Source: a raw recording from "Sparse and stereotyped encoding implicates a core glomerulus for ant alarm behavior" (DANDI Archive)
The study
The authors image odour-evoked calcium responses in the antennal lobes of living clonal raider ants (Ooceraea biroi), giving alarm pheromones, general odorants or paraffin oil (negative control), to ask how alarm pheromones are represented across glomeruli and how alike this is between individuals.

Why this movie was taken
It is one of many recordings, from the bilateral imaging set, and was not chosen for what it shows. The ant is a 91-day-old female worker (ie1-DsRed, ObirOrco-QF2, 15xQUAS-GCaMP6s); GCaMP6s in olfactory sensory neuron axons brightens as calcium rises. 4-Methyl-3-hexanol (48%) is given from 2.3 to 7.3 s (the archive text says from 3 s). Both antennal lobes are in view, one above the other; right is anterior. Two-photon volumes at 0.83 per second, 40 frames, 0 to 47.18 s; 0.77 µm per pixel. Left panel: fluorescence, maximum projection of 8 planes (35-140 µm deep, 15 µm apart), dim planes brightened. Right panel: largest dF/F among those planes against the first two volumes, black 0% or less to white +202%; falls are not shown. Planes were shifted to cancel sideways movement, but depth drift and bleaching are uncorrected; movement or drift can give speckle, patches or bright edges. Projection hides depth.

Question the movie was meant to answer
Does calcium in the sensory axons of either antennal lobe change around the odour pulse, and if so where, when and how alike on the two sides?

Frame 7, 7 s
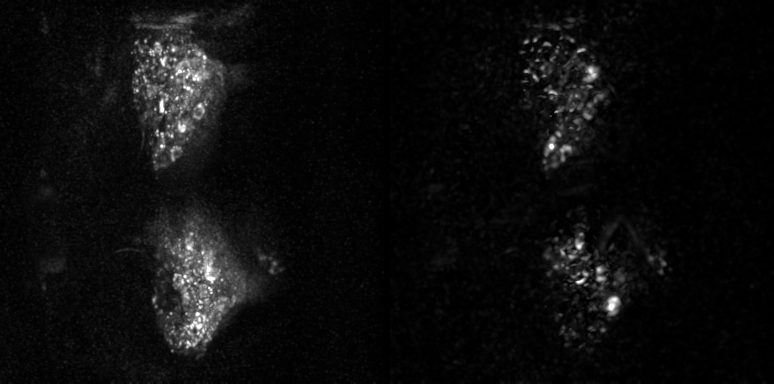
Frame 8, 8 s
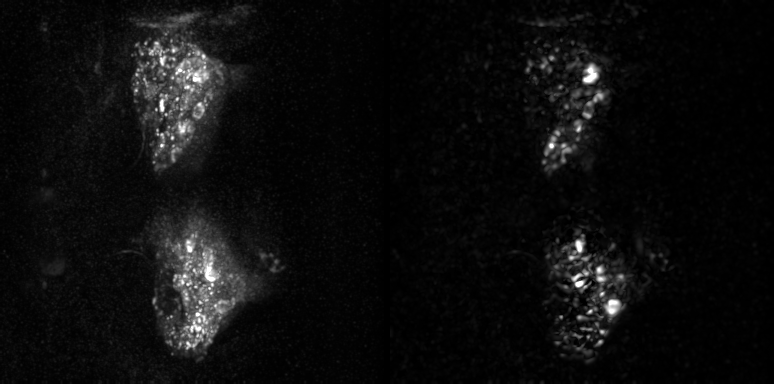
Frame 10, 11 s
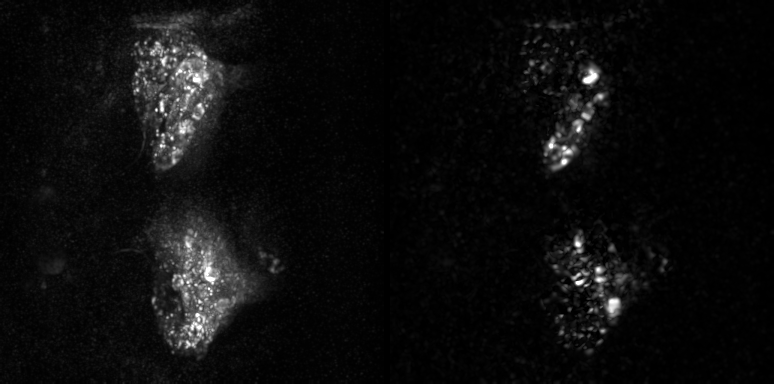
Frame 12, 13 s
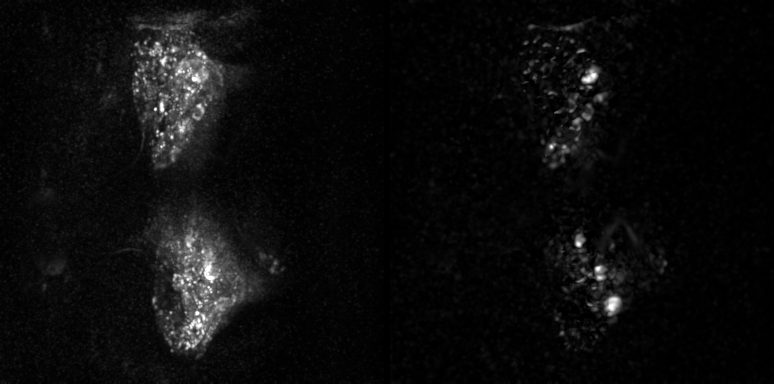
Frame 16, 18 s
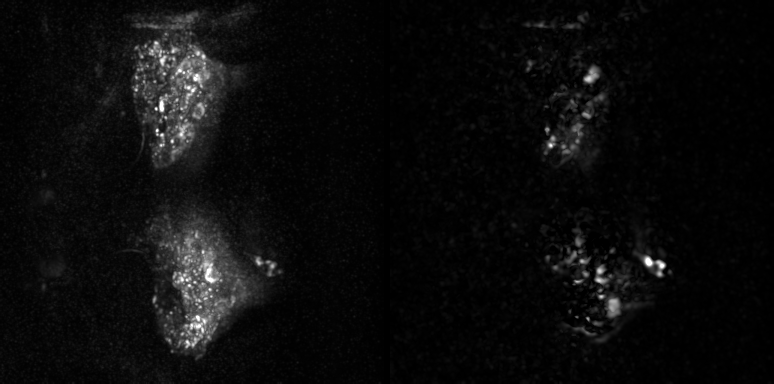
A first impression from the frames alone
The odour map may be a mirrored set of three sites, not one mirrored pair with unmatched extras. In the steadier volumes at about 15-16 s each lobe keeps a row of three signals running from the anterior-lateral edge toward the midline. If the two main sites define the mirror line, the first lobe's nearer chain patch falls close to the partner of the second lobe's pair, and the next, roughly triangular chain patch falls close to the partner of the medial-posterior patch. The notes called that last patch unmatched. Receptor-specific convergence on both sides would predict such a shared set (inference). My alignment was made by eye on the contact sheets. The match is imperfect: the triangular patch is still clear at 22 s while the medial-posterior patch has largely faded, and the projection hides depth.

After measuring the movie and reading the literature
Alarm odour spots repeat; mirrored triple unproven
In one ant, an alarm pheromone lit the same few spots in both of the brain's smell centres in two presentations out of two and not with plain oil, but flattened images cannot prove that three spots per side are mirror partners.

What could not be tested comes first. Whether three sites in one antennal lobe partner three in the other depends on depth, and these movies are flattened. The best substitute, aligning lobes by outline alone, left sites 2 to 19 px from their proposed partners and mostly did no better than jittered positions (P 0.29-0.37 at two thresholds, 0.04-0.06 at the tightest) [31].

The responses themselves are sound. In this ant, seven of seven sites (three in the lower lobe, four in the upper) rose in two of two presentations of 4-methyl-3-hexanol and none of one with paraffin oil [19]. Raw fluorescence rose too [21]. The weakest, the upper ring-shaped site, was 49% in the first trial against a random-site 99th percentile of 23%. The row is not simply three: the upper lobe has a fourth repeatable site, and the lower a weaker fourth [32]. The medial tip of the upper lobe flashes with oil as well [8, 21].

The proposed pairing remains open. The two strongest sites and their neighbours are 36 and 35 px apart on the two sides [30], but that is one distance, not a proof. Assigning the third lower site to the triangular upper patch leaves a rigid misfit of 6.6 px, and 7.2 px in the repeat [19, 31]; random chain sites do as well in 64% of draws [21]. A more medial, unreliable spot fits better. The third lower site fades faster than its proposed partner, convincingly in one of two trials [32].

A mirror describes the response images better than other arrangements in three of three bilateral odour trials from two ants, but only barely in this movie (0.771 v 0.760), and not in oil [15]. The second ant looks mirrored by eye [9]. Yet from its end pairs only two of four intermediate sites are predicted well [21], and its outline alignment is inconclusive against local jitter [31].

The most economical reading is ordinary: a few repeatable glomeruli per lobe, probably mirrored at coarse scale, viewed at unequal tilt. That the spots are glomeruli, and that partners share a receptor, is inference. Projection could both create and hide partners.

The nearest paper opened (PMC11265976) recognises six alarm-responsive glomeruli by position and shape in the right lobe [23, 29]; carpenter-ant lobes are anatomically symmetrical (PMC2841603) [27]. The source study imaged both lobes of three ants, including this one [12], but could not be read [18]. What is left as new is small: two-lobe responses to this alcohol in two ants, with no three-pair map established in any of three trials.

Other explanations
1. C' pairs with a more medial upper site (b4 or a diffuse deep patch near (196,160)): about 30%. For: rigid rms 2.5/3.8 px with b4 [19, 31]. Against: b4 flashes with oil; the diffuse patch rises only weakly (about 20-38% in trial 2, no clear rise in trial 1) [21].
2. C' has no visible upper partner, through tilt, depth or a real left-right difference: about 30%. For: the lobes look differently oriented [20]; no alignment settles a partner [31]. Against: the other ant looks largely symmetrical [9].
3. Movement or drift made the whole pattern: under 3% for the seven listed sites (oil flat, repeat trial, raw rise) [19, 21]. It is likely for the bright streak anterior to the lower lobe and for single-frame flashes at the upper medial tip [8].
4. Apparent mirror fit by chance: cannot be excluded for the third pair (64% of random draws fit as well as b3) [21]; the first two pairs rest on a single distance.

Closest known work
Nearest paper opened: PMC11265976 (opened; 16, 23, 29). Same line of work and method: six alarm-responsive glomeruli (PGb, PGa, G1-G4) recognised across ants by position and shape. Differs: right lobe only; 4-methyl-3-heptanone and 4-methyl-3-heptanol. Left as new relative to it: only a two-lobe response to 4-methyl-3-hexanol in two ants, without established partners; the unread source paper may already cover that.
PMC2841603 (opened; 27): Camponotus fellah, left and right lobes symmetrical in glomerular number and cluster layout; anatomy, and imaging mostly of right lobes.
PMC10334690 (source): tried, could not be opened [18].
PMC13733831 (opened, short text only, no match; 28).
A honeybee study of bilaterally symmetrical odour coding is recalled from memory and was not found [26]; a lead only.

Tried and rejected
Repeated or spliced frames: none in the four bilateral movies [11]. Saturation: under 200 clipped pixels in any frame [6]. Trace correlation as a pairing test: rejected, all sites share the odour time course (C' correlates 0.94 with A, 0.96 with b1, 0.65 with b3) [19]. Outline-based alignment: run, inconclusive and dependent on the threshold [31]. Decay as a mismatch test: significant in 1 of 2 trials for C'-b3; the interval includes zero in 2 of 2 for B'-b2 [32]. Depth comparison: not possible here.

Effect of processing: projection could make sites at different depths look like one row or like mirror partners, or split true partners. The right panel's largest-dF/F rule can promote drift speckle and hides falls; two baseline volumes make dF/F noisy. My frame medians reduce single-frame flashes. Processing is unlikely to have made the odour-locked rises, but could have made or spoiled the pairing.

